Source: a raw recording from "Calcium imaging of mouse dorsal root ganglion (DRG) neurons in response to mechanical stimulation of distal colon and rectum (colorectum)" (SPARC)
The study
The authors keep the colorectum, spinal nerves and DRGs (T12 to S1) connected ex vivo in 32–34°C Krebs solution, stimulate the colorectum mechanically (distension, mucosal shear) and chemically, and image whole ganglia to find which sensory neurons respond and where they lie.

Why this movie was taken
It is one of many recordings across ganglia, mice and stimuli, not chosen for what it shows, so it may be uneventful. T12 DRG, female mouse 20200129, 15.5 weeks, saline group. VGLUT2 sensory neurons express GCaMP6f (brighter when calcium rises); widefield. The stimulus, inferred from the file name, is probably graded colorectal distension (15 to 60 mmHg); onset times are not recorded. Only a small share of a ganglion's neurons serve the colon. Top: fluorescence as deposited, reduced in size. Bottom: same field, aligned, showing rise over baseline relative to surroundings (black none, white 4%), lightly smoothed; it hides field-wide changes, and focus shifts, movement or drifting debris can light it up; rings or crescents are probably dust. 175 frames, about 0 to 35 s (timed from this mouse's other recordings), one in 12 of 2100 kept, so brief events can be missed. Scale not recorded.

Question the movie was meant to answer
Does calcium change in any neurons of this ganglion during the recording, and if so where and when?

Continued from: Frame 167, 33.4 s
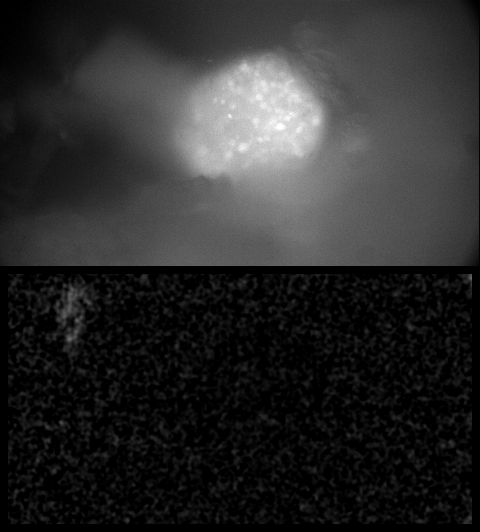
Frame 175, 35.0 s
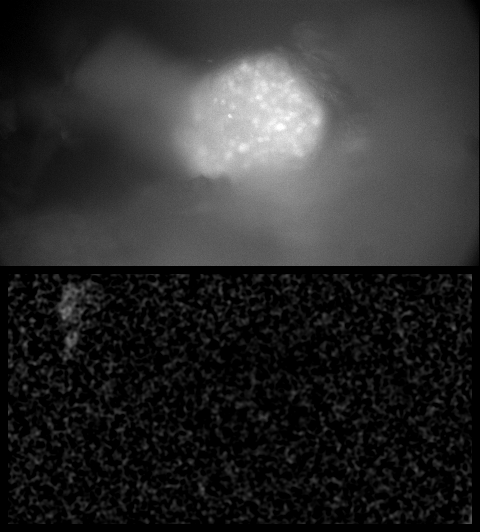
The neuron near the opposite margin ends the recording with its calcium still raised, so its activity is not one bounded episode. Its soma-sized spot returns at 34.4 s and is clear at 34.6 and 34.8 s; at 35.0 s it is only just detectable because the whole map becomes grainier. Its own fluorescence stays nearly 4% above the starting level throughout, most of the way back to its earlier plateau. Renewed spiking would hold it there. The cell has thus climbed, declined over many seconds and climbed again, which suits waxing and waning drive; only the pressure trace could show whether distension sets that rhythm. A smaller speck nearer the centre shows at 33.8 and 34.8 s, but changes too little to call firing. The central neuron keeps its small early step to the end.

The tissue by the presumed nerve is only weakly bright at 33.6 and 34.0 s, brightens at 34.2 s, weakens again and returns by 35.0 s. It keeps to the same edge without travelling along the nerve, which still points to movement rather than calcium in axons.

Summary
This T12 ganglion holds sensory neuron cell bodies whose peripheral axons run toward the gut and other tissues. Spikes invading a soma open voltage-gated calcium channels, GCaMP6f brightens, and pumps and exchangers then clear the calcium.

Most neurons showed no detectable change throughout. One soma, near the margin opposite the fibrous one, began to brighten near 3.6 s, reached almost 5% above its starting level by about 9 s and held it until about 20 s. It then declined slowly to about 2% near 29 s, and climbed again from 30 s to nearly 4% by the end. Repeated spiking that waxes and wanes explains this best. A central soma stepped up by about 2% between 2.5 and 4 s and stayed there; a weak extra signal beside it, perhaps a neighbour, lasted from about 11 to 14 s. A soma near the presumed nerve fired two brief transients, at 5.2 and 25.1 s. The tissue at the nerve's edge swung back and forth, and the raised somata did not follow it.

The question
Yes: calcium probably changes in at least three neurons. The best evidence is the soma near the margin opposite the fibrous one, low at 0 to 3 s, high from 9 to 20 s, lowest near 29 s and high again from 32 to 35 s. The rise map shows it only from 8 to 23 s and after 31.5 s, because its baseline lies above the cell's early level; the raw fluorescence shows the rest. The central soma's early step is equally compact and is hidden in the map. The brief transients near the nerve come from one place and look alike. The extra central spot is less certain, and a faint patch toward the nerve at 12 s is tentative. Flat neighbours and independence from the moving tissue favour calcium, although slow local focus change is not fully excluded. Without the pressure trace, colonic responses cannot be separated from spontaneous firing. Sparse sampling and the map's insensitivity to field-wide changes mean some activity may have been missed.

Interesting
1. The marginal neuron took over five seconds to load with calcium, held it for some 11 s, and lost over half of it across about 9 s before climbing again. I am confident of this time course, but not of its cause. In published work on this preparation each distension step lasts 5 s (PMC6513768); if so here, the smooth plateau outlasts a step and shows no staircase. A soma at the same place also swells slowly, by about 3%, in a recording of this layer made with mucosal shear. That could mean an afferent sensitive to both stimuli, or a slow rhythm of its own. Logged pressure and no-stimulus recordings would separate these, and retrograde labelling would show whether it serves the colon.

2. The central neuron rose about a second before the marginal one and never came down. The two could share a trigger and differ in adaptation, or be independent. My confidence in the step is moderate to high, in any link low. Repeated trials with full-rate traces would show whether the order recurs.

3. The transients at 5.2 and 25.1 s almost certainly come from one cell, and a soma at the same place gives about nine similar transients in 35 s during the shear recording. Spontaneous firing is therefore a good candidate. Blocking nerve conduction between colon and ganglion would test whether its spikes arise peripherally.

